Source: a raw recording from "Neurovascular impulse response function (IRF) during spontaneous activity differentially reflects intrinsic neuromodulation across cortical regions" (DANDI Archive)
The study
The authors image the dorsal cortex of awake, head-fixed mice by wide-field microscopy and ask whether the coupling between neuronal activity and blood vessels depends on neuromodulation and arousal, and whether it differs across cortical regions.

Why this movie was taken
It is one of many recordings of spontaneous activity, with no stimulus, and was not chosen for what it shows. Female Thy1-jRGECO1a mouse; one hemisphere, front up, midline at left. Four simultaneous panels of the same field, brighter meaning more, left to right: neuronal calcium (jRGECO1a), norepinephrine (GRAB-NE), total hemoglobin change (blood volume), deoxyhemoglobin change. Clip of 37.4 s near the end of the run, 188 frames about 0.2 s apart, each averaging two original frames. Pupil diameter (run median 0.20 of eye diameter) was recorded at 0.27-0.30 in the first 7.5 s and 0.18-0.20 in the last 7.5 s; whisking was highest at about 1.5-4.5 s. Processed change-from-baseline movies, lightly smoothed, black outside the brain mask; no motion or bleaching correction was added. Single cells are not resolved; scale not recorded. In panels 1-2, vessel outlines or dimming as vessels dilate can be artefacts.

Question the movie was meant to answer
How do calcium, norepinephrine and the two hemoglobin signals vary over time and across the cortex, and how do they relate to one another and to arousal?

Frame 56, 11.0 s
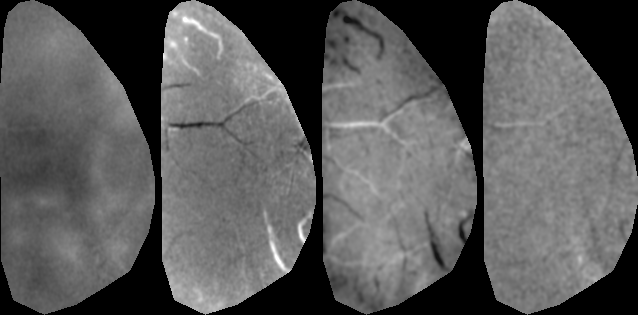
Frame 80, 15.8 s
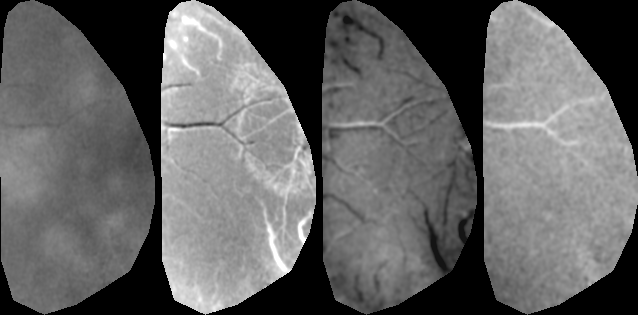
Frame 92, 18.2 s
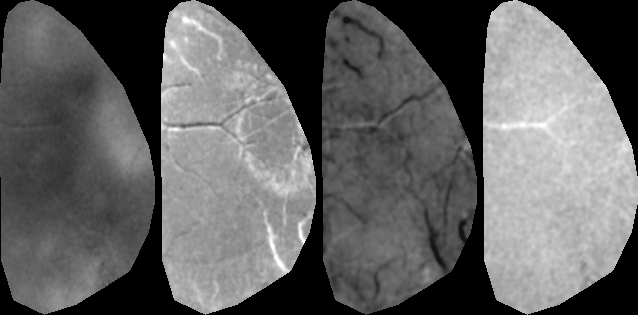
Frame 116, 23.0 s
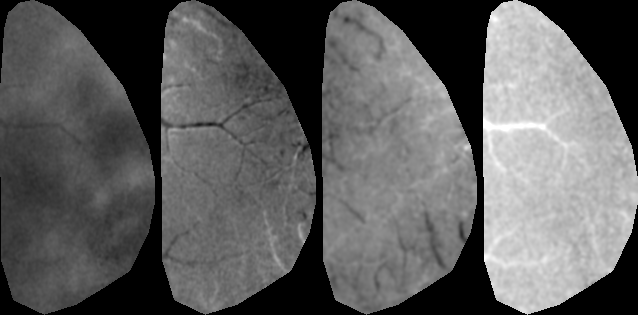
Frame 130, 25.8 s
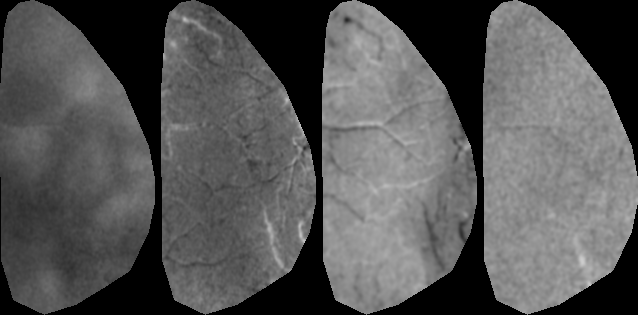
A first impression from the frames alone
A recurring oval ring in GRAB-NE has no matching ring in the blood-volume map. Seen: a stippled ring or horseshoe brightens at the same place at 6.4, 7.4, 9.6, 15.8, 18.0 and 22.4 s, with a darker interior, and in part later (28.8, 35.4 s). It comes when blood volume falls, so absorption explains its timing. Total hemoglobin shows no comparable ring, so a simple mirror of local volume does not explain its shape. The same zone darkens in a fine mesh when vessels fill (23.4, 27.8 s). Inference: the ring may be a zone of unusually high gain, such as a watershed between arterial territories, a border of sensor expression, or the edge of the barrel field with different capillary density. A ring of true noradrenergic release is possible but less likely.

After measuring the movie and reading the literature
Rings in norepinephrine maps are probably optical artefacts
In 5 of 6 recordings opened (two mouse labels), fixed ring-like zones make the norepinephrine sensor's brightness swing about 1.4 to 1.6 times as much as the tissue around them while blood volume there does not swing more, in step with blood volume, which points to a measurement artefact whose cause is untested.

What is missing first: no raw baseline images, histology, session dates or source paper were available, and the suggested refuting test, hemoglobin regression, did not remove the ring. The cause is therefore untested.

What is seen is clear. When cortical vessels empty, an oval band of lateral cortex and a patch in front of it brighten in the norepinephrine panel; when vessels fill, the same zone darkens in a fine mesh. Outlined on the first half of the clip, it swings 1.55 times as much as its surround in the second half, while total hemoglobin, deoxyhemoglobin and calcium do not (0.98, 0.97, 0.99). Choosing high-gain pixels inflates such a number, so I repeated the choice in ring-free tissue: 25 control boxes reach at most 1.25, against 1.40-1.55 in 7 of 7 ring zones, and matching the smoothing of the panels changes little. The first reader's claim that blood volume has no comparable ring holds.

The behaviour is mainly vascular. The excess follows blood volume inversely (r about -0.87), at zero lag in four zones and one frame late in three; norepinephrine never comes first, as it should if it constricted the vessels (established knowledge). Shading of green fluorescence by blood can imitate GRAB-NE signals and varies over cortex and depth; this is already in print (PMC12119086).

Rings occur in 5 of 6 movies opened, but these cover only two mouse labels and three vessel maps. The second movie with this mouse's label has different vessels, so the main ring is not confirmed in the same brain. The one movie without a ring has almost no norepinephrine-blood coupling and is a weak negative. Rings lie in different places in the three vessel maps, with a front and a back zone in one mouse, which speaks against a barrel field border. In that mouse the large vessels align between sessions while the front zone differs, which speaks against a fixed vascular territory.

Two measurements limit my reading. Hemoglobin regression leaves a visible ring with 1.31 times gain, so a simple mis-scaled blood correction is not the whole story. Noise that would indicate dimmer fluorescence is raised in two movies (1.20, 1.19) but near control level in the third brain's zones (1.08-1.10). A border in the amount or depth of sensor expression remains my leading guess, then altered membrane or window; true ring-shaped release is unlikely.

The averaging and excerpting of this clip could not draw a ring in one channel only; the authors' division by baseline and blood correction might. The archive record mentions no ring; the paper itself was not seen. What is left as new is the ring geometry, not the mechanism. Regional norepinephrine estimates crossing these zones in these recordings may be inflated.

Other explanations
(1) Ring of true NE release with vasoconstriction, about 0.07. For: gain 1.31 left after Hb regression. Against: NE never leads HbT, swings both ways, mesh texture, no HbT ring, different places in 3 vessel maps. (2) Barrel field or other fixed area border, about 0.04. For: the main ring is lateral. Against: other places in the other vessel maps, two round zones in Thy1_280, no Ca or HbT ring; no atlas registration was possible. (3) Watershed or denser vessels, about 0.1. For: vessel-like texture. Against: HbT gain 0.98 in the main ring; zone shape differs between Thy1_280 sessions whose large vessels align. (4) Meninges, scar, adhesive or window, about 0.25. Compatible with the shape; normal HbT noise and gain speak mildly against. (5) Selection of high-gain pixels, motion, display or saturation, under 0.03: selection explains up to about 1.25, not 1.40-1.55.

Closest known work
PMC12119086 (opened, passages), nearest: hemodynamic occlusion in GFP and GRAB mice is large, differs over cortex and depth, and widefield GRAB-NE1m resembles GFP. Same: mechanism and sensor family. Different: no ring-shaped gain zone in the passages read. Left as new: the ring geometry, its 1.4-1.55 NE-only gain, and its survival of Hb regression. PMC11177117 (opened, passages): same kind of system and correction; says brightness variation should not affect relative changes apart from noise; ACh sensor, no ring. PMC7647397 (not opened, abstract): depth sources of widefield fluorescence. PMC4922613 (not opened, abstract): local and global hemodynamics.

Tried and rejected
Came out against my reading: ring survives Hb regression (1.31); noise evidence for dim baseline is near control level in Thy1_280; the main movie and 16124034 do not register; selection alone gives gains up to 1.25; NE and HbT ring differences correlate at -0.67. In 16124005 HbT gain is 0.84 and Hb explains less there (slope -0.58, r -0.77). Inconclusive: ring growth by radial profile in Thy1_280; posterior zone correlation 0.25-0.35 against nulls of 0.19-0.23, partly shared vessels. Could processing have made it? The display averaging (2 or 3 frames), 1 px smoothing, 8 bits and excerpting could not create a ring confined to one channel and place; unequal smoothing was tested and does not explain it (1.52 at 1.5 px). The authors' dF/F division and Hb correction could have, and raw frames would be needed. The clip was drawn from the half of the run with most pupil variation, which may enlarge the blood swings but not shape them. A check crashed on an empty null mask and was rerun as a check.

